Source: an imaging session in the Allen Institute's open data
# Agreement and conflict: how a running mouse's visual cortex compares a patch of motion with its background

A running animal sees the whole world slide past. Anything that moves on its own shows up as a small region that disagrees with this flow. In the mouse described here, some excitatory cells of the anterolateral visual area (AL) signalled that disagreement. They fired when a small patch of dots moved against a moving background, much less for a uniform flow, and hardly at all for the patch alone. Other cells in the same field did the reverse, and lost most of their response when that one patch broke ranks.

The mouse ran almost without pause, and this shaped what its cortex saw. Running swung the eye toward the nose and carried the recorded part of primary visual cortex (V1) off the patch. The moving dots, in turn, changed how fast the mouse ran.

## The system and the experiment

V1 feeds a ring of higher visual areas. Three of them, AL, the anteromedial area (AM) and the rostrolateral area (RL), are known to link V1 to frontal motor cortex (Frontiers in Neuroanatomy, 2023, PMC10203190). AL and AM are also known to respond to coherent motion more strongly than V1 does (Nature Communications, 2020, PMC7366664).

The subject was one four-month-old male, head-fixed on a running disc beside a single screen, with no task or reward. Its excitatory neurons made the calcium indicator GCaMP6f, which brightens when a cell fires. All four areas were imaged together for 69 minutes, 9.5 times a second, each at a shallow depth (163–181 µm) and a deeper one (272–301 µm). This gave 717 cells: 248 in V1, 147 in AL, 135 in AM and 187 in RL. Deep cell bodies in AL and AM were about 17 µm across, against 13 µm elsewhere, so they may belong to upper layer 5.

Small gratings first mapped each cell's receptive field, the part of the screen that drives it. After full-screen gratings and blank screens came 2,024 one-second displays of bright moving dots, separated by half a second of darkness. Each showed a central patch roughly 20° wide, a full-screen background alone (uniform motion), or both moving in different directions. Usually either 60% or 100% of the dots shared a direction, a property called coherence. The mouse ran for 99% of this period, at a median of 29 cm/s.

## AL holds conflict cells and agreement cells

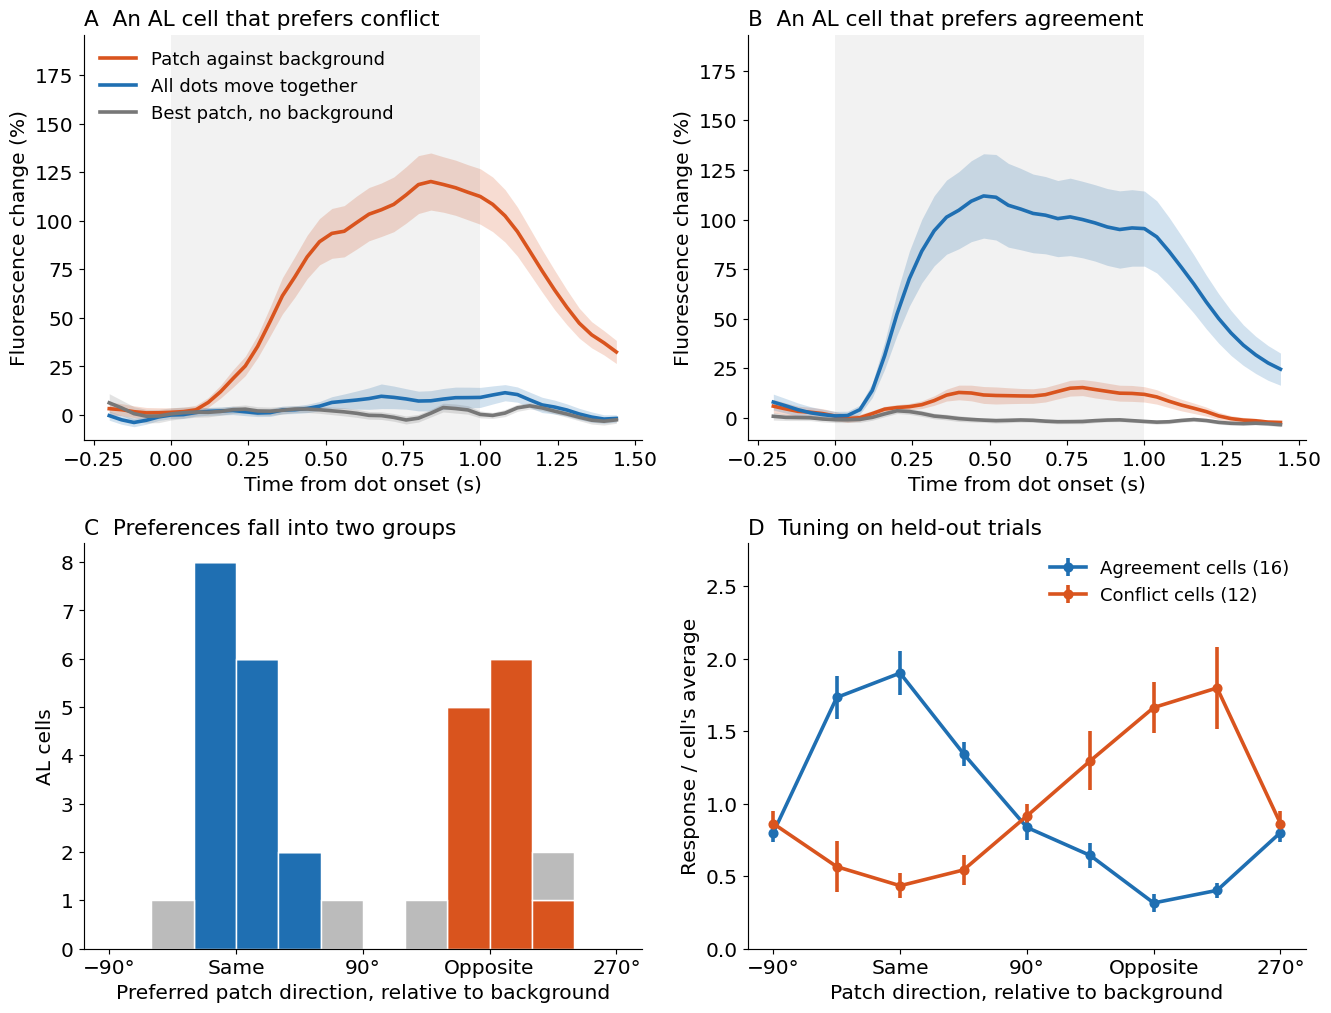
With the background held constant, the direction of the patch mattered to 32 of the 147 AL cells (22%), where chance would give one or two. It mattered to only 5 cells in AM, 3 in V1 and 1 in RL, but those three fields mostly looked away from the patch.

The AL cells fell into two groups (panel C). Twelve conflict cells preferred a patch moving within 45° of opposite to their favourite background. Sixteen agreement cells preferred one within 45° of the same direction. Only four lay between, although that range covers half of all angles. About half of each group lay at the greater depth, which held under a third of AL's cells.

The effects were large. On trials not used to find their preferences, conflict cells responded three to four times more to opposed than to uniform motion. Agreement cells responded about six times more to uniform than to opposed motion (panel D). In both groups the preferred patch, shown alone, evoked a median of under 5% of the best response, although three agreement cells did respond well to it. Most of these cells therefore need the background, and the patch sets how strongly they answer it.

Conflict cells followed the relation between the two motions. Eleven of the twelve also preferred an opposing patch on their second-best background. In the nine for which that background ran at right angles to the first, the preferred patch direction turned with it, by a median of 88°. In agreement cells it turned only part of the way, by about 57°.

The preferences held across the two halves of the session and across coherence levels. Of the 32 cells, 27 stayed sensitive after allowing for running, pupil size, slow drift and the glow of surrounding tissue. Because the two groups offset each other, AL's mean activity was almost the same for opposed and uniform motion. Yet the pattern across 130 AL cells told the two apart on 89% of trials, against 70% in AM, 58% in V1 and 54% in RL, with chance at 50%. The mere presence of a patch was not the cue, since AL barely told one only 45° off course from uniform motion (56%).

These cells also leaned toward the flow that running normally produces. Seventeen of the 32 preferred a background moving front to back, compared with 12 of the 73 other direction-tuned AL cells.

The likeliest mechanism is a direction-tuned surround. The nine conflict cells that could be mapped had receptive fields centred a median of 20° from the middle of the patch, mostly beyond its rim. For such a cell the background would supply the drive, while the patch would sit in its surround and suppress it when moving the same way. Agreement cells may instead pool one direction over a wide region and be inhibited by the opposite one. Both ideas are guesses, and a response to the border between the two motions would also fit.

Excitatory cells in the mouse superior colliculus are known to be suppressed by a matching surround and boosted by an opposing one (eLife, 2018, PMC6050041). AL could thus inherit the comparison. However, the conflict cells' preference emerged 0.05–0.1 s later than that of the agreement cells, which leaves room for an extra step within cortex.

## Running moves the map as well as amplifying it

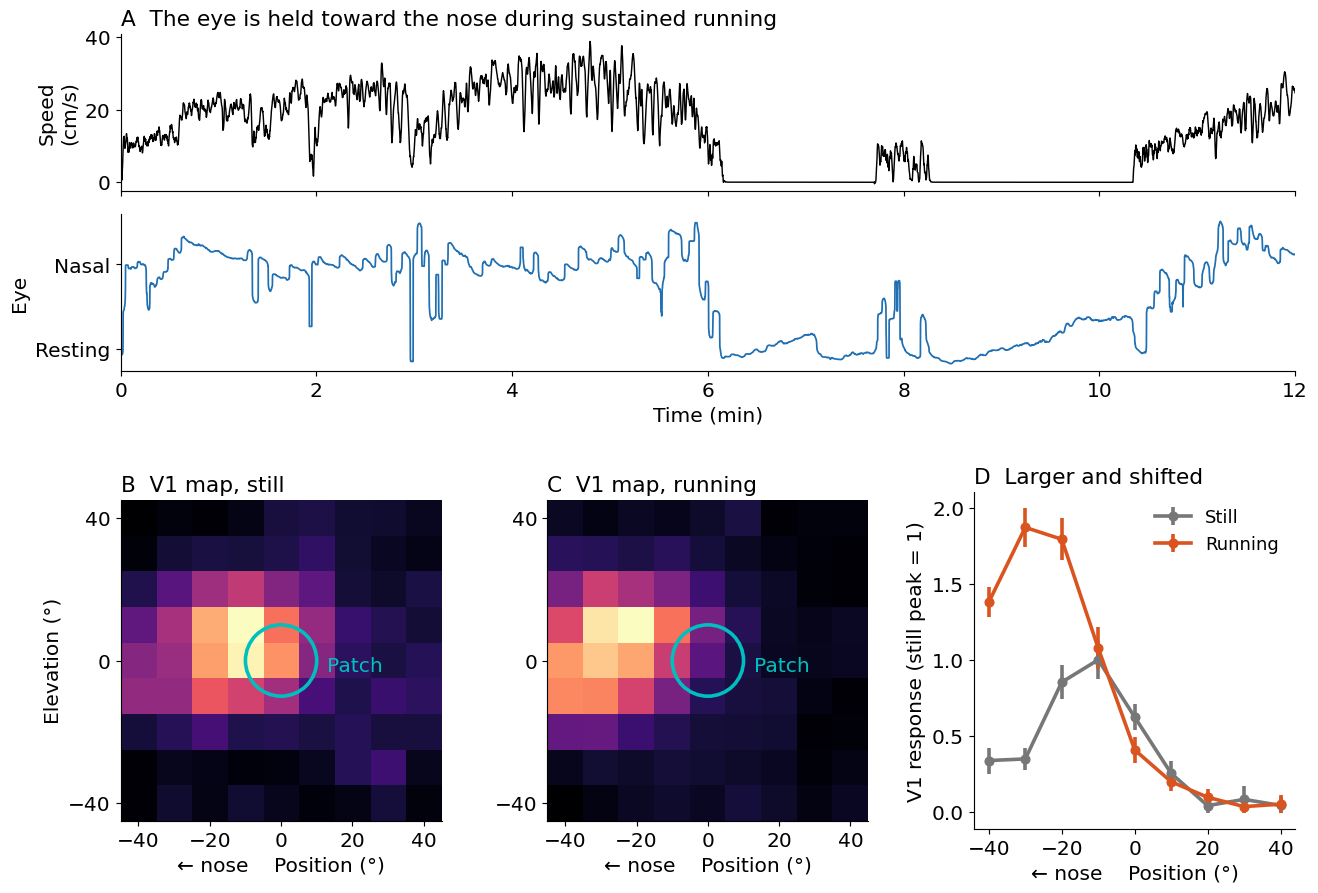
During the mapping the mouse took two long rests, and its eye sat in a different position during them. At rest, the recorded V1 cells collectively looked at a point 12° to the nasal side of the screen centre. During running that point lay 26° to the nasal side, a shift of about 15° (95% interval, 11–17°) with no vertical component. Of the cells mappable in both states, 46 of 50 in V1 and 30 of 32 in AL moved toward the nose, by a median of about 17°. AL's pooled map moved about twice as far, perhaps because running also changed which cells responded.

The map returned when running resumed, which rules out drift. Even within running, it lay 11° further forward at one extreme of eye position than at the other. The simple explanation is that the cells stayed fixed to the retina while the eye turned toward the nose, a direction inferred from the maps themselves. An animal may gain from looking ahead when it moves, but only one eye was filmed, so whether both converged is unknown.

Running also raised V1's peak response 1.8-fold, in line with earlier work (Current Biology, 2013, PMC3661981). Shift and amplification together made the effect of running depend on where the stimulus was (panel D). At 30° nasal, running increased the response about fivefold. At the screen centre it brought no increase at all.

The eye kept its running position during the dots, so these V1 cells mostly saw background. So did the AM cells, which looked above and in front of the patch, while the AL field straddled it. V1's lack of conflict cells here is therefore no evidence that the comparison first arises in AL.

## A few cells announce that the lone patch has vanished

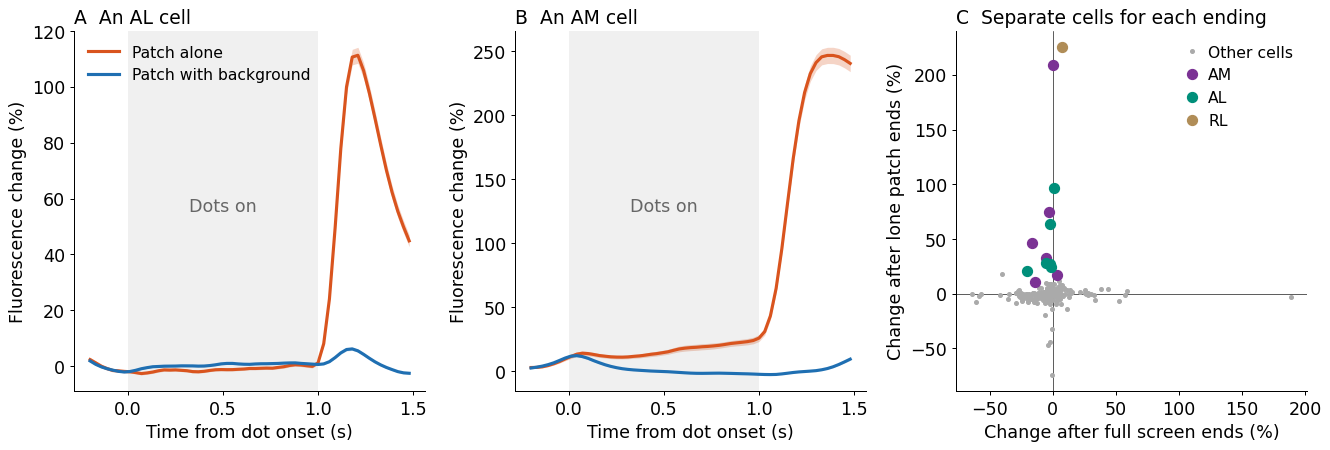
Thirteen cells fired when the lone patch disappeared, but barely or not at all when the same patch disappeared together with a background. Six were in AL, six in AM and one in RL. Their fluorescence rose by a median of 32%, and by over 200% in two cells, whereas after a full screen it changed by −2%. Three of them responded on at least 90% of lone-patch trials and on only 3–4% of the others.

None gave a comparable response to the patch's appearance, and twelve were indifferent to its direction. Another 22 cells responded when the full screen went dark, and almost no cell responded well to both endings (panel C).

The signal unfolded in order of area and depth. The four shallow AL cells reached half their peak 0.08–0.10 s after the patch vanished. The three shallow AM and RL cells followed at 0.15–0.19 s, and the six deep cells at 0.21–0.40 s. This could be a relay, although so few cells cannot establish one, and calcium may build up more slowly in large cells.

These may be detectors of a small object's disappearance, silenced by a wide surround. The mouse tended to slow during lone patches, but the cells responded just as well when it sped up. A second rival survives, however. Lone-patch trials were much darker, and the pupil was 1.6 times wider by their end. Some cells may report dimming only when the eye has not just seen a bright field. Indeed, the RL cell and one AM cell fired strongly on the one occasion when a grey screen turned black. The four fast AL cells did not, but the two strongest responded 1.5–1.9 times more when the preceding display had also been a dim lone patch. Recent light seems to matter even to them.

## V1 and AM treat the same flow differently

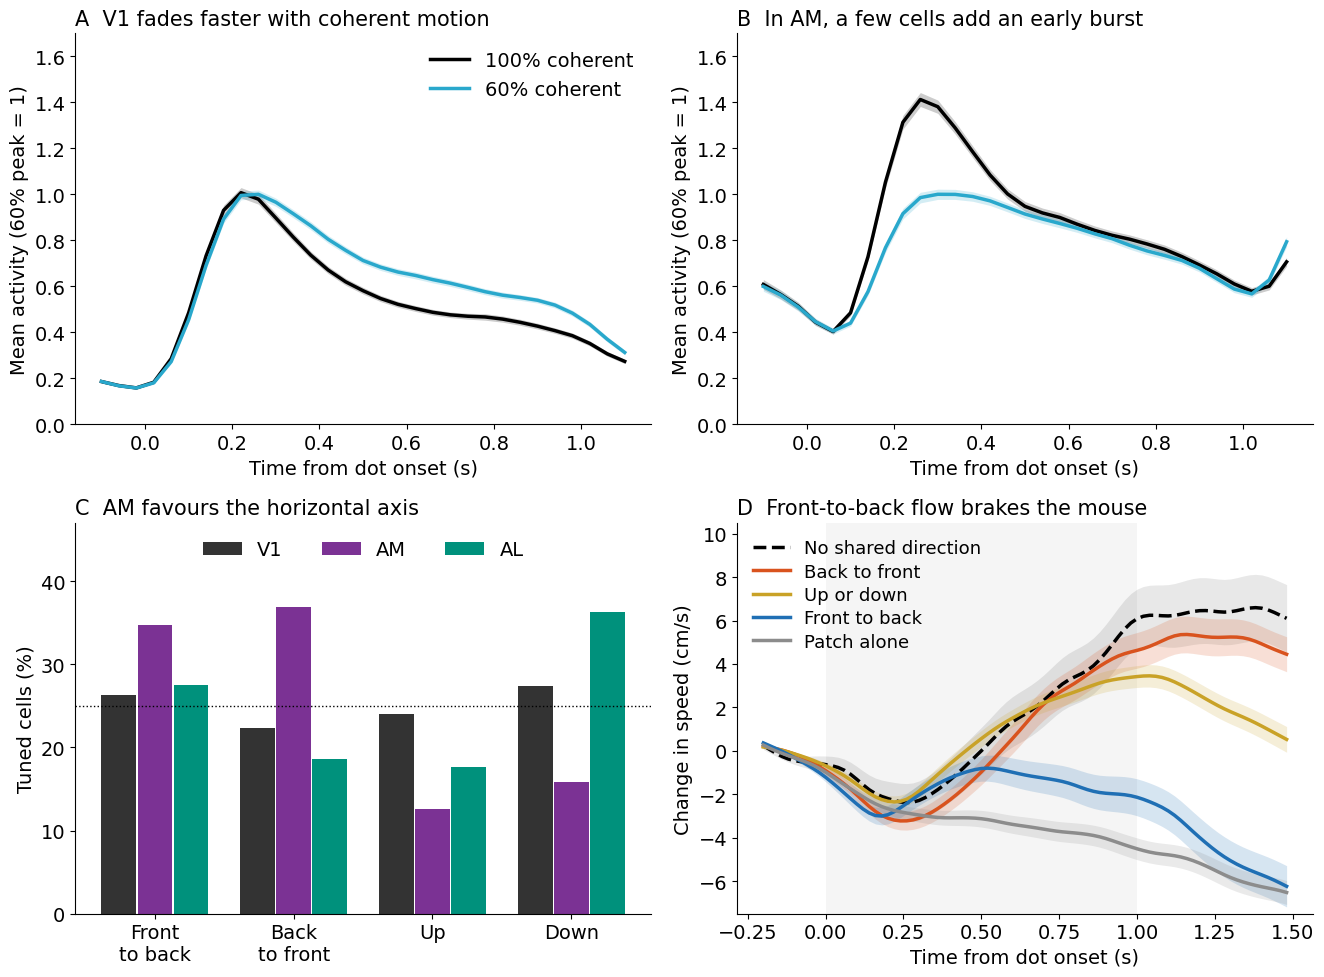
The direction of the background was widely represented. It modulated 71% of cells in V1, 72% in AM and 69% in AL. In each of these areas, 130 cells identified which of four fully coherent directions had been shown on 93–97% of trials.

V1 covered the four directions evenly. AM favoured the horizontal axis, which 70 of its 97 tuned cells preferred (72%, against 49% in V1; panel C). Shallow AM cells leaned toward front-to-back motion, by 24 cells to 16, and deep ones toward back-to-front, by 20 to 10. That depth difference is only suggestive. Within V1, shallow cells separated opposite directions more sharply than deep ones, with a median selectivity of 0.75 against 0.44 on a scale where 1 means no response to the opposite direction.

More coherent motion made V1 more selective rather than more active. Its initial mean response was the same at both coherences, but in the second half of the display it was 21% lower for fully coherent dots (panel A). Forty V1 cells were reliably weaker then, and eight were stronger. The loss fell on the cells' non-preferred directions, where responses were 31% lower. Responses to the preferred direction began 20% higher and ended level. At 60% coherence, stray dots probably give every cell a little of its favourite motion. Adaptation, or suppression from a uniformly moving surround, may add the late decline.

AM instead responded 36% more to fully coherent dots in the first 0.4 s (panel B). This agrees with its reputation for coherent motion, but it was not a property of the whole area. Twenty-six cells increased their early response and 14 decreased it, and removing five strong cells erased the net excess.

Direction became readable in all three areas at about 0.12–0.16 s. Well-driven cells then built up at different rates, reaching half their peak at a median of 0.21 s in V1, 0.27 s in AL and 0.31 s in AM. The higher areas thus receive the signal promptly, and may sum it for longer, although calcium signals alone cannot show that.

## Full-screen dots speed the mouse up, unless they flow front to back

Nothing the mouse did affected the screen, yet it adjusted its pace to the dots (panel D above). Most full-screen displays sped it up: by 4.7 cm/s for fully coherent back-to-front flow, about 3 cm/s for vertical flow, and about 5 cm/s for dots with no shared direction. Front-to-back flow instead slowed it by 2.2 cm/s. The gap of 6.9 cm/s between the two horizontal directions was about a quarter of its usual speed. It emerged after roughly 0.6 s, shrank to 4.0 cm/s at 60% coherence, and was present in every quarter of the dot period. During a lone patch, on an otherwise dark screen, the mouse slowed by about 4.5 cm/s whatever the direction.

Two influences seem to combine. A bright field of moving dots urges the mouse on, and front-to-back flow applies a brake. The brake has the sign of a stabilising reflex: a world sliding backward suggests that the animal is going faster than it intended. Mice are known to turn reflexively in response to moving dots (Scientific Reports, 2018, PMC5955912). With a screen on only one side, the change in speed could also be an attempted turn.

These changes of pace do not explain the cells' direction tuning, which appeared well before the speeds parted. Allowing for running left the number of tuned cells almost unchanged in V1 and AL, and about a tenth lower in AM.

AM carried a small hint of what the legs would do. For the same background, preceding display and pace so far, its activity in the first 0.4 s predicted the later change in speed with a correlation of 0.17. Mismatched trials and the other areas gave less than 0.1. This is only about 3% of the variation, and it did not carry over to lone-patch trials. AM may help to set the pace, or may simply reflect arousal or an early copy of the motor plan.

## This part of RL followed the body more than the screen

Only 3 of the 187 RL cells had a mappable receptive field, and 14 were tuned to background direction. RL's signals were weaker, but that is not the whole reason. Among cells with at least one clear calcium transient per minute, fewer than a fifth were tuned in RL, against 78–86% elsewhere.

The cells did follow locomotion, or the arousal that comes with it. Their transients were 2.2 times more frequent during running than at rest, with a similar ratio around the single stop in front of a black screen. The other areas rose nearly as much during the mapping, by about 1.7 times. Within running, however, RL cells favoured the slower moments. Of 75 active cells, 26 fired more when the mouse was slower and 9 when it was faster. During the dots AM leaned the same way, by 30 cells to 15, and V1 the other way, by 14 to 40. Being in motion and moving fast may thus be separate influences.

RL is known to contain direction-selective cells (Nature Communications, 2020, PMC7012930), so this silence should not be generalised. A faint response of the surrounding tissue at the upper nasal corner of the map suggests that these cells looked mostly beyond the screen.

## The code is sparse, and neighbours do not share directions

The median cell produced one to two clear transients per minute in V1, AL and AM, and about 0.6 in RL. A typical transient lasted half a second at half height and raised fluorescence by 54–80%. Single spikes probably went unseen.

In V1, AL and AM, only about 6% of cells gave a transient on any one full-screen display. The most active tenth of the cells supplied 48–68% of the activity. The median tuned cell gave a clear transient on just 5–12% of presentations of its favourite direction.

Cells within 50 µm of each other shared a preferred direction no more often than chance: 25% of pairs in V1, 27% in AL and 31% in AM. Their trial-to-trial fluctuations were only weakly linked, although missed spikes make such links look weaker than they are. Correlations were 0.02–0.04 for such neighbours, 0.01–0.02 beyond 200 µm, and 0.01 or less between areas. Nearby cells probably share some input while drawing their direction preferences from different sources. Weak coupling would help unreliable cells add up to an accurate report of the flow.

## What remains open

This is one mouse, with one small field per area, and each field looked at a different part of the screen. Differences between areas are therefore entangled with differences in position. The firmest result is local: within one field of AL, in a running animal, separate cells reported whether a small region moved with its background or against it. Placing the patch on V1's running-state receptive fields would show whether that comparison is already present one step earlier.

